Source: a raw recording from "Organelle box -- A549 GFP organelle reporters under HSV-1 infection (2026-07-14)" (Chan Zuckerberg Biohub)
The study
Live A549 human lung adenocarcinoma cells, each well carrying one GFP-tagged organelle marker, are left uninfected or infected with mCherry-tagged herpes simplex virus 1 (HSV-1) at MOI 3 and imaged by spinning-disk confocal every 3 h.

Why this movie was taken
It is one of 18 uninfected control fields for this marker, collected for comparison with 32 infected fields; it was not chosen for what it shows. Four panels of one field: top left, GFP, labelled ATG101 (autophagosome formation sites), but the name is doubtful because the pattern matches EDC4 (P-bodies) on other plates, so two lines may have been swapped; top right, label-free phase, one plane; bottom left, viral mCherry channel, one plane; bottom right, Hoechst (DNA), one plane. 0.351 µm per pixel. Seven frames, at 0, 3, 6, 9, 12, 15 and 18 h after virus was added to the infected wells; no virus was added here. GFP is a maximum projection that may miss part of the cells' depth. Gamma is 0.7, contrast is fixed and bright parts can saturate; bleaching, drift and focus are uncorrected. Cells can move, divide or detach unseen between frames.

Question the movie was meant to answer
Without virus, how do the GFP marker's pattern and brightness, the cells and their nuclei look over 18 h, and do they change?

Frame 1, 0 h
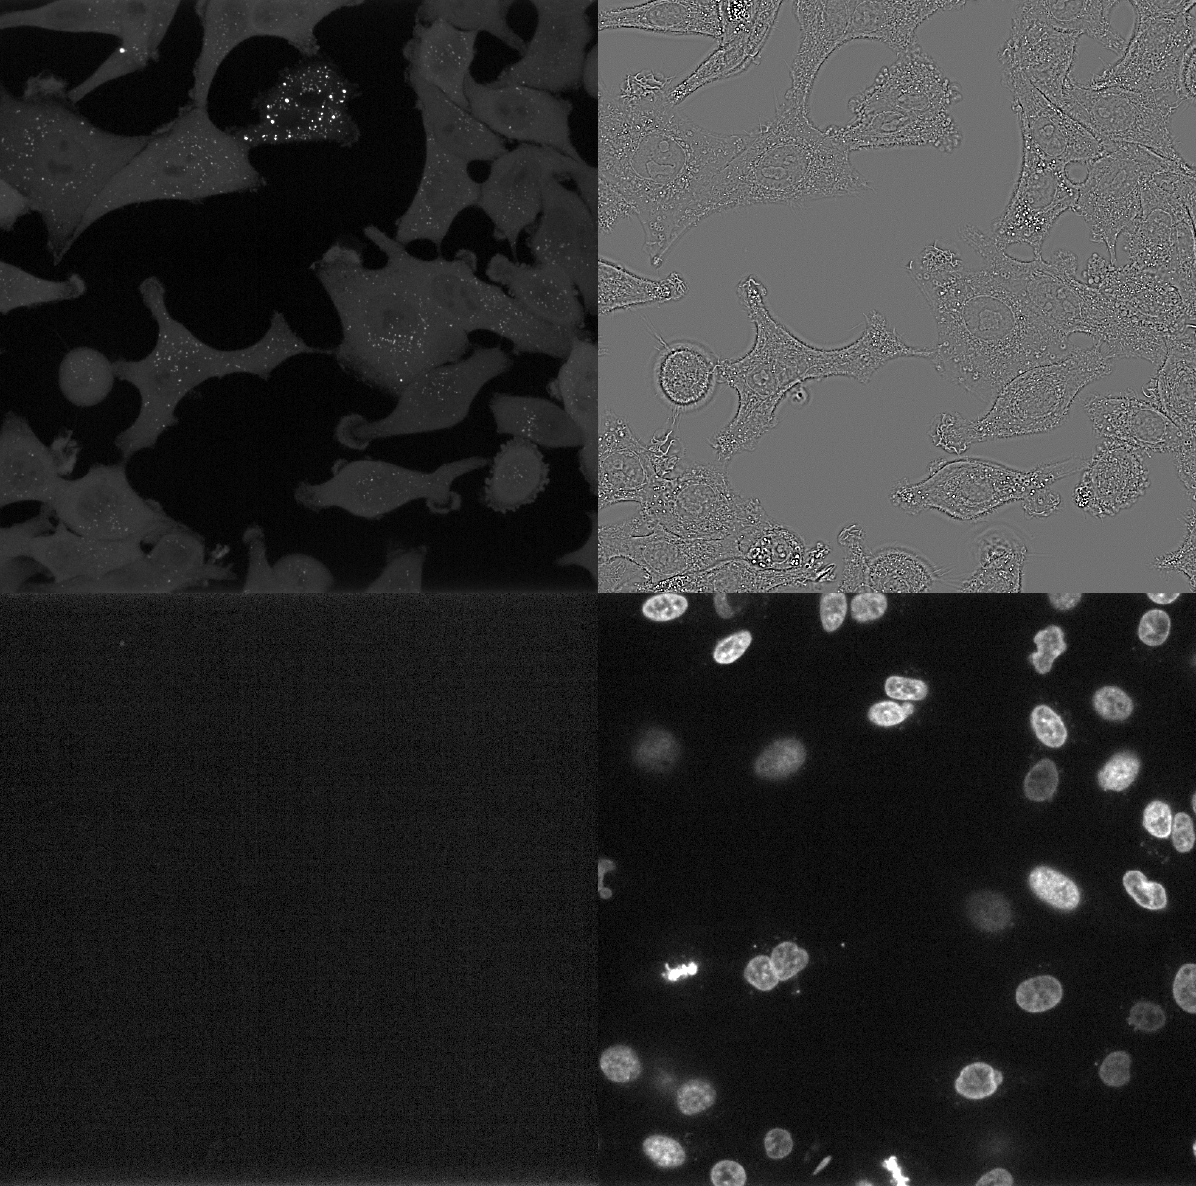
These are A549 lung adenocarcinoma cells, growing as a sub-confluent epithelial line that spreads, crawls and divides. The GFP-tagged protein sits in a diffuse cytoplasmic pool plus small puncta. If it is ATG101, the puncta would be ULK1-complex sites where autophagosomes start, usually sparse and short-lived in fed cells. If it is EDC4, they would be P-bodies, where the decapping scaffold gathers with untranslated mRNA. Many discrete dots in most spread cells, without any imposed starvation, lean toward P-bodies but do not settle it. HSV-1 could disturb either system, so this virus-free well sets the baseline.

The culture is now proliferating and adherent: cells extend ruffled protrusions into open ground, and interphase nuclei are mostly smooth ovals, a few lobed. Two rounded cells hold compact, intensely Hoechst-stained chromosomes, so they are in mitosis; their GFP is nearly uniform, which fits the known dissolution of P-bodies in mitosis, though early autophagy is also damped then. The star-shaped cell appears binucleate. One ruffled cell, overlying two adjacent nuclei, carries far larger, brighter puncta than its neighbours, perhaps from stress or higher expression. The viral mCherry channel shows no cell signal, as expected without virus.

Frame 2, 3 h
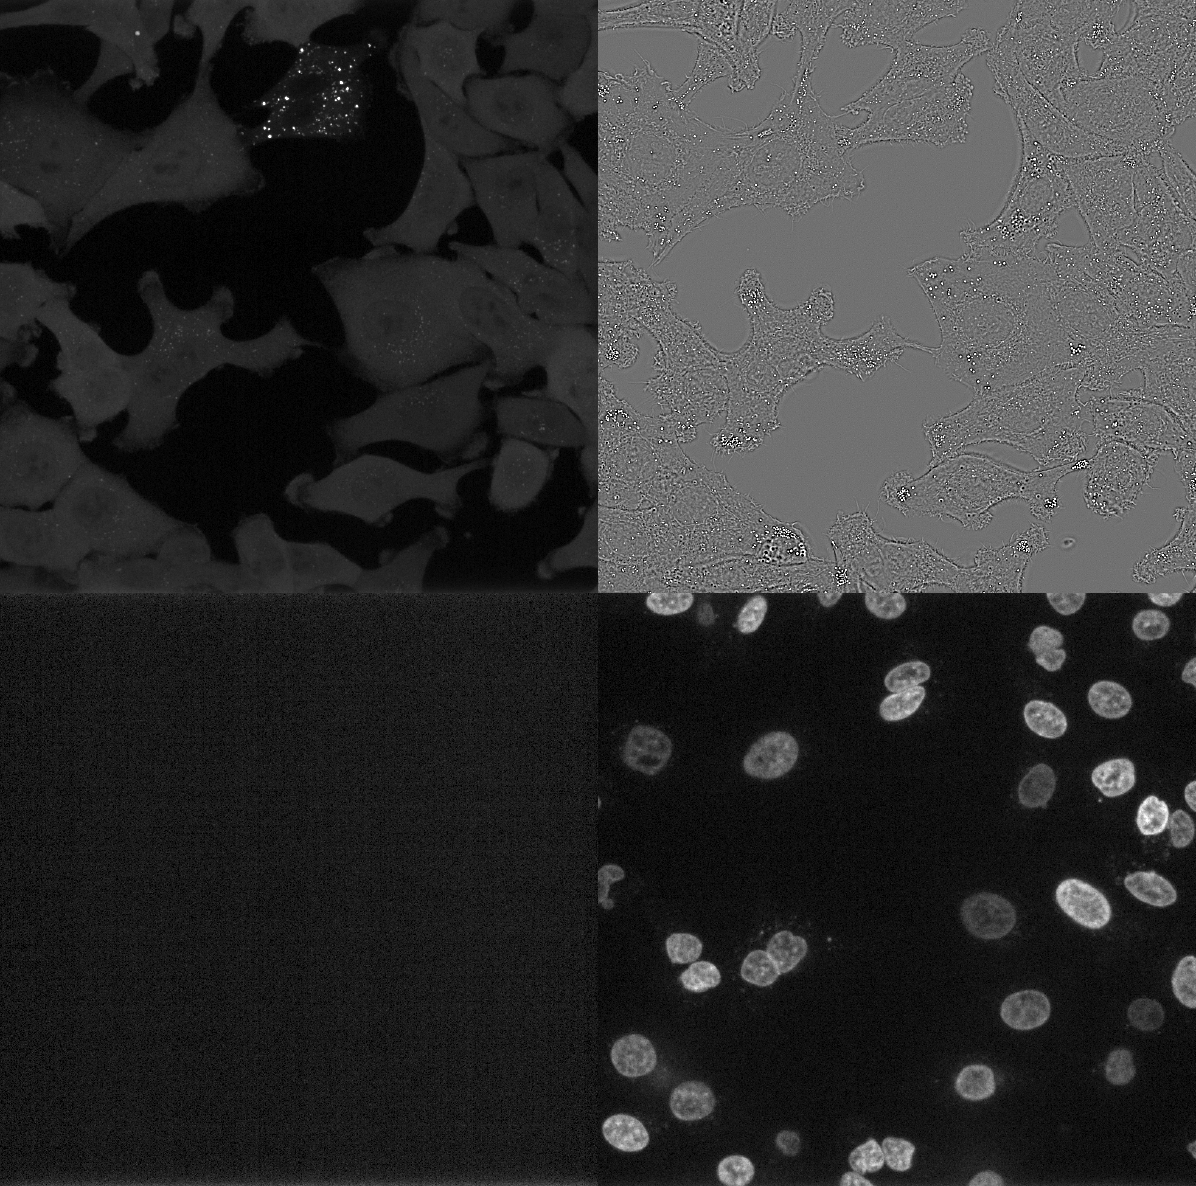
Both mitotic cells have left mitosis within 3 h: each chromosome mass has become two close, similar-sized nuclei with decondensed chromatin, and the rounded cells have flattened. Chromosome segregation and nuclear reassembly evidently succeeded, but no boundary is clear enough between the left-hand nuclei to confirm cytokinesis. The star-shaped cell still holds two touching nuclei, supporting binucleation; the large-puncta cell has spread with its two nuclei still paired, so it is probably binucleate too.

In most other cells the GFP puncta are fewer and fainter, and the diffuse pool has dimmed. Bleaching could explain the overall dimming, and focus changes could hide dots, since some flat cells' nuclei are now sharper. Yet puncta seem to have lost more than the cytoplasm, so granules or autophagosome sites may also be dispersing, perhaps as cells recover from handling. The outlier keeps large puncta, probably more stable assemblies. This drop occurs without virus, so similar early loss in infected wells would not by itself indicate infection.

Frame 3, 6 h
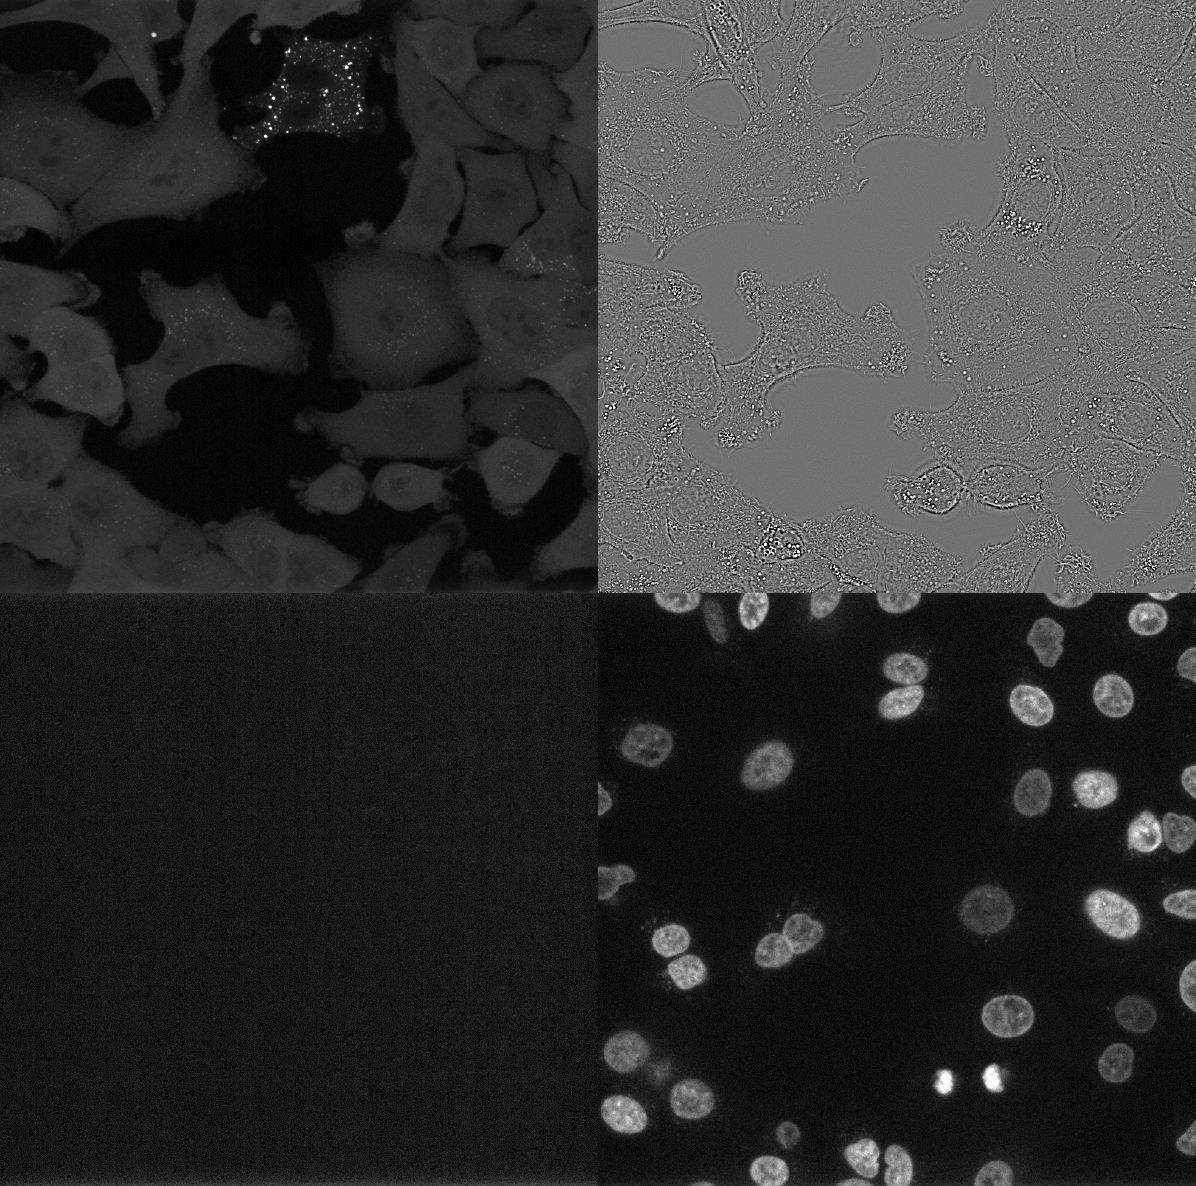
A cell that was spread and in interphase at 3 h has entered mitosis, rounded up and is finishing division. Its single nucleus has been replaced by two compact, intensely Hoechst-stained chromosome sets, one in each of two rounded bodies still joined by a narrow waist. This is late anaphase or telophase with cytokinesis well advanced: the actomyosin ring has probably almost closed, while the chromatin has not yet decondensed. Both bodies show even GFP with few or no puncta, repeating the mitotic pattern at 0 h, though this cell was already nearly punctum-free at 3 h. A boundary now runs between the two left-hand daughters from the earlier mitosis, so they look separated, and fine dots have appeared in them.

Elsewhere the early loss of puncta has not continued. Fine dots persist around the nucleus of the large flat cell, a cell at the right edge shows brighter clusters, and the outlier keeps many. The diffuse pool has risen by about a fifth since 3 h, almost to its 0 h level. Cumulative bleaching cannot produce a rise, so it explains the earlier drop less well; settling after handling or a focus change remains possible. The star-shaped cell has withdrawn its long arm, with its two nuclei still touching. The mCherry channel stays empty.

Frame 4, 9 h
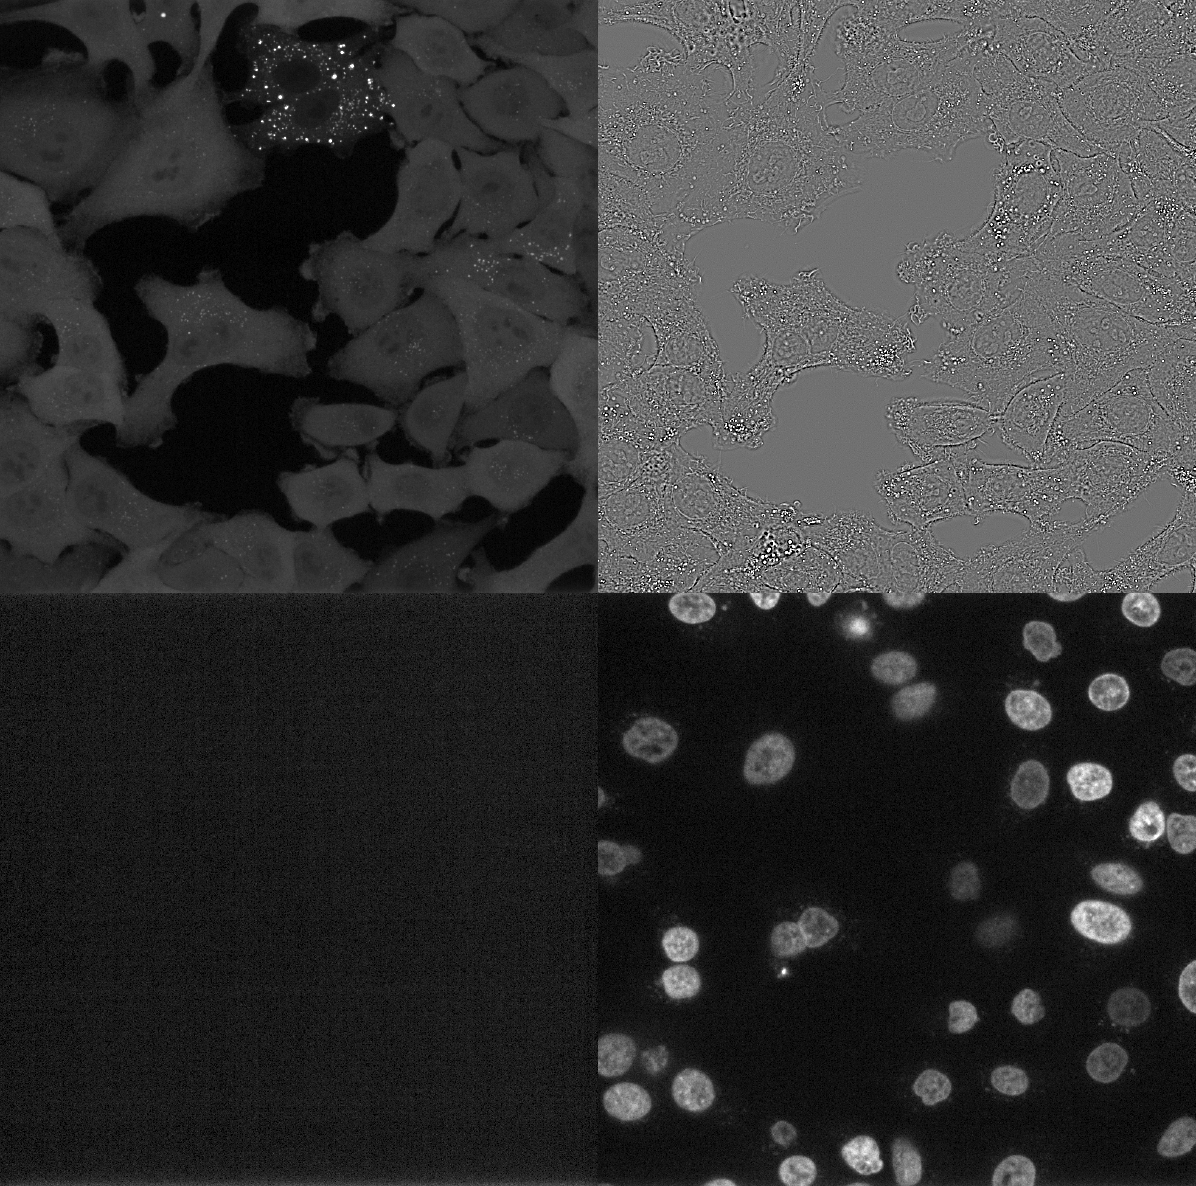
Proliferation is now reshaping the lower right of the culture. The telophase pair seen at 6 h has flattened into two adherent cells with decondensed, interphase nuclei, so mitotic exit succeeded. The spread cell just above them has gone through mitosis unseen within these 3 h: two smaller nuclei replace its one, in two cells still joined by a thin strand, probably a midbody bridge awaiting abscission. The large flat cell probably divided too, since two small, dim nuclei and two cells occupy its place; their nuclei are blurred, probably lying outside the Hoechst plane.

The new daughters mostly show diffuse GFP, but one from the large flat cell has fine dots, suggesting that puncta can re-form soon after division. Across the other cells the diffuse pool has risen by about another quarter, now exceeding its 0 h level, and puncta edge up but stay far below 0 h. Net synthesis of the tagged protein would fit, though cells fill the imaged depth differently as they spread and crowd. The outlier's puncta, about half as many again as at 6 h while the cell has spread, surround two separated, GFP-poor nuclei in apparently continuous cytoplasm, strengthening the binucleate reading. A blurred, intensely Hoechst-stained mass near it, with small specks beside it, could be mitotic but looks more like dying chromatin. No viral mCherry appears.

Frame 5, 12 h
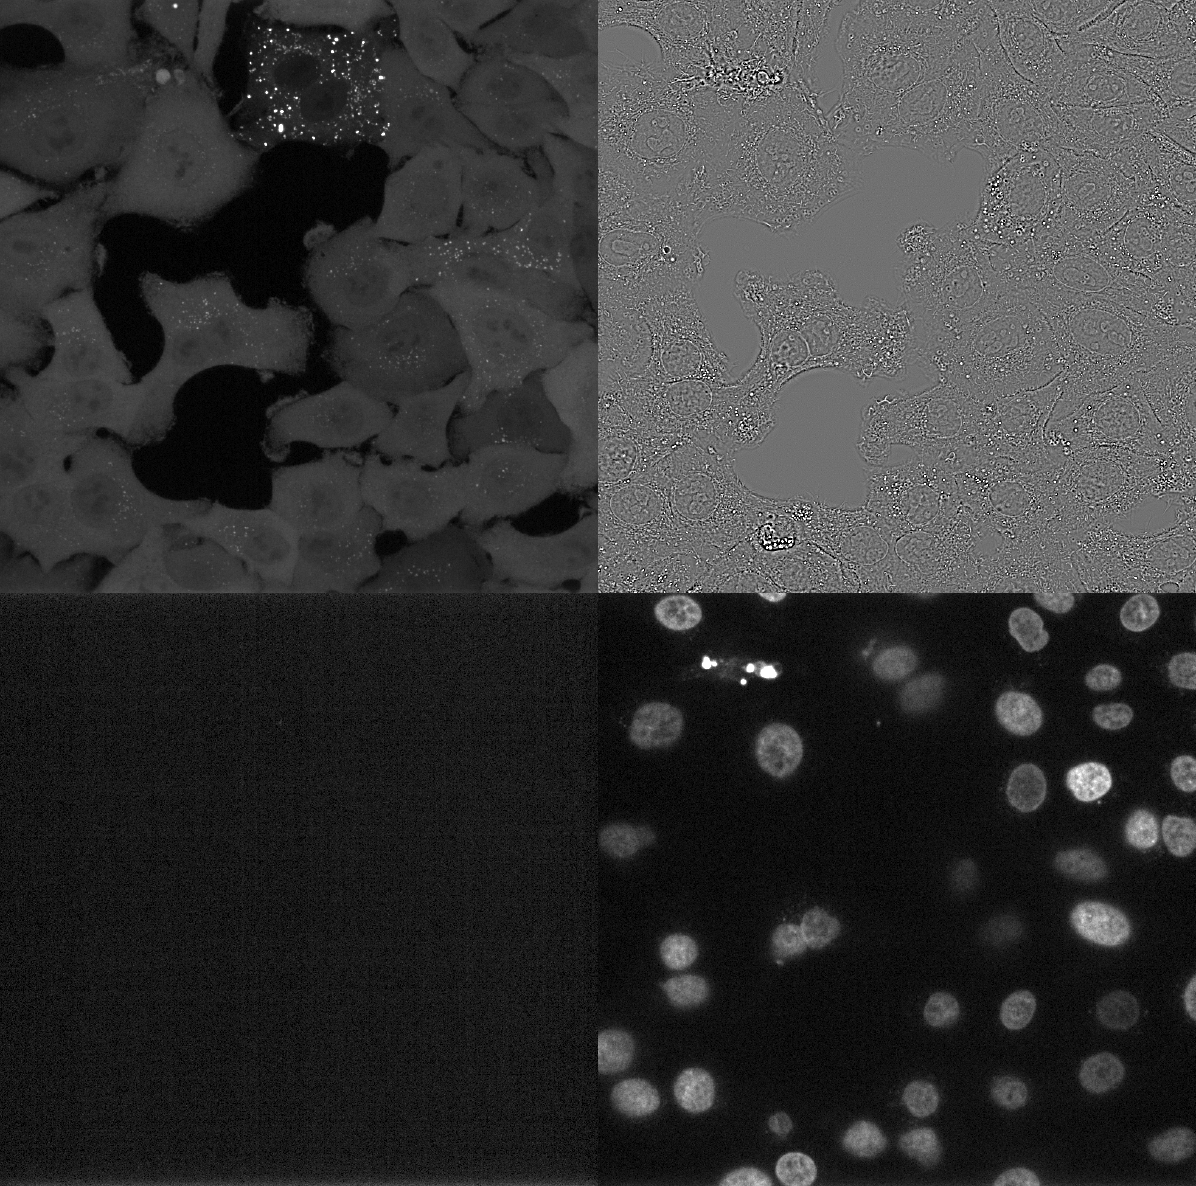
A cell between the two large spread cells at the upper left has died, most likely by apoptosis. Its chromatin lies in several compact, intensely Hoechst-stained spheres, with refractile debris and two round GFP blobs nearby. Nuclease cleavage and caspase-driven nuclear breakup would produce this pattern. The cell is probably a local one: a thin, dim nucleus lay close by at 6 h and was missing from the Hoechst plane at 9 h. The blurred mass seen at 9 h lay about 40 µm away, and faint specks remain near its site beside the outlier's nucleus, so it may have been a separate death. With no virus here, this is background death.

Proliferation continues: one nucleus in the upper right group has been replaced by two smaller ones, so mitosis was completed between frames. The lower-right daughters have flattened and the thin bridge is no longer visible, consistent with abscission. Their spreading, with cells crawling in from the left, is closing the open ground.

Puncta are more evident in several interphase cells, notably those at the right, and the left-hand daughters from the first mitoses now hold clear clusters; the diffuse pool has risen slightly. This argues against progressive loss, though nuclei are blurrier here, so a focus shift could contribute. The most recent daughters stay mostly diffuse. The outlier persists, healthy-looking and binucleate, and mCherry remains empty.

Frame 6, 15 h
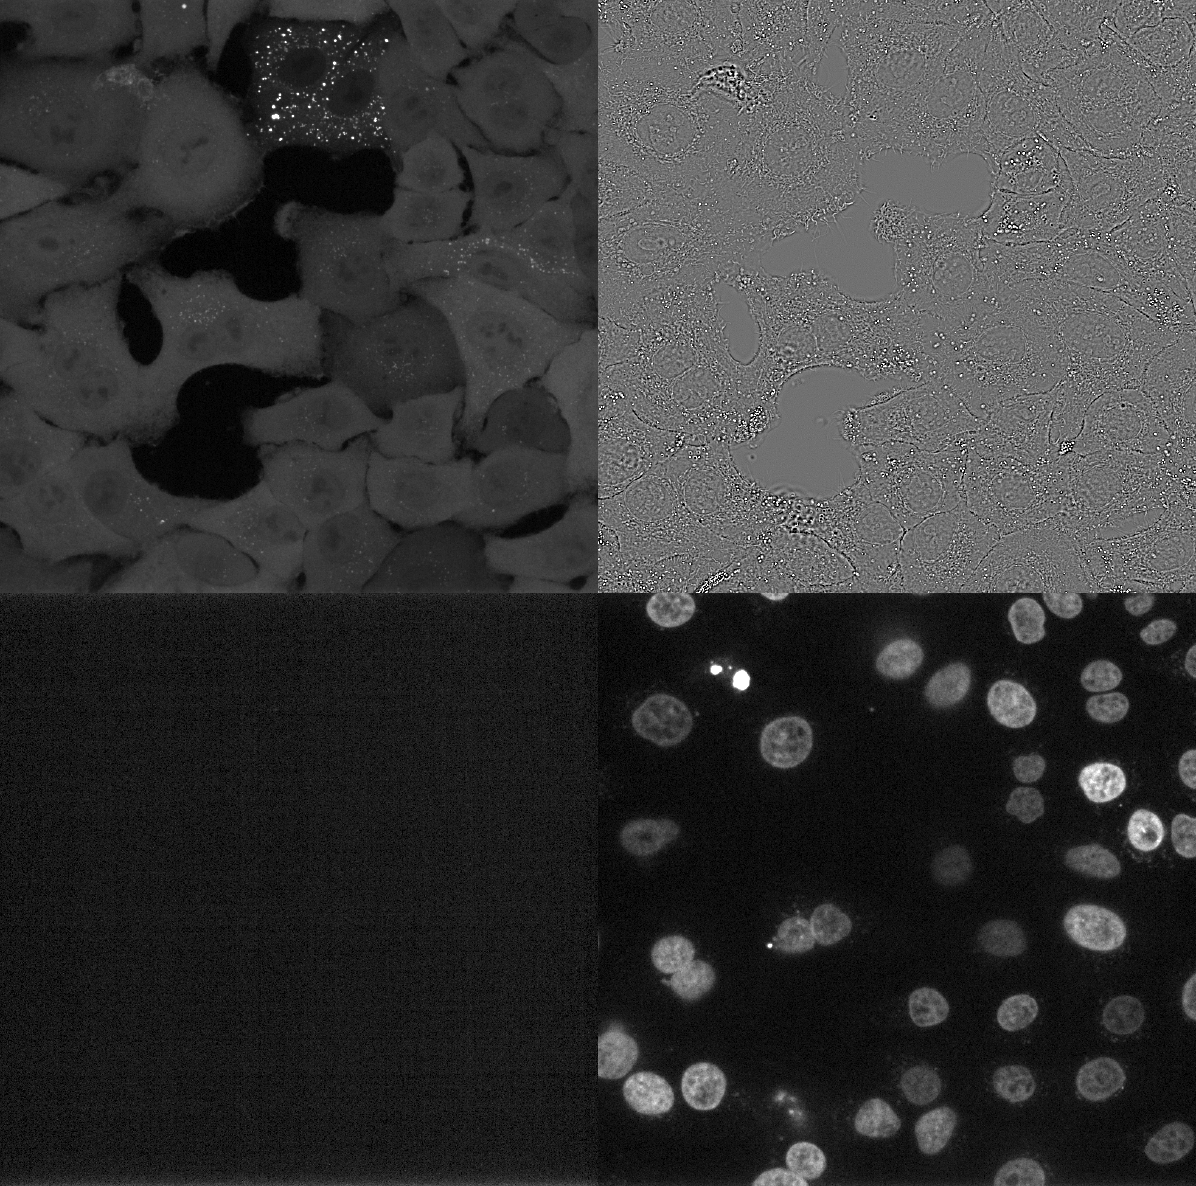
Division, death and spreading continue together in this virus-free culture. A cell beside the open ground has completed mitosis between frames: two small, decondensed nuclei replace its one, and two compact cells share its place. A second division was completed in a dim-GFP cell at the upper right, where two nuclei, each about half the area of the former one, lie in two adjoining bodies. GFP in both pairs is mostly diffuse, like that of earlier daughters. The boundary seen between the left-hand daughters until 12 h is no longer visible and their nuclei touch; either one daughter now overlaps the other, or they have become one binucleate cell.

The apoptotic cell's chromatin has gone from several intense spheres to two main ones, with only a patch of debris in GFP; fragments have probably been shed or engulfed by neighbours. A second cell, near the bottom, seems to be dying. Its small nucleus, within refractile, vacuole-like material at 12 h, has given way to faint Hoechst specks and granular remains.

Spreading cells have met across the gap, splitting it into smaller spaces, as expected of actin-driven protrusion into open ground. The outlier's nuclei are farther apart and sharper, in continuous, punctum-rich cytoplasm. Elsewhere, puncta remain clearest in the elongated right-hand cell but are sparser in some neighbours, so the 12 h increase was not sustained; the diffuse pool is level. mCherry remains empty.

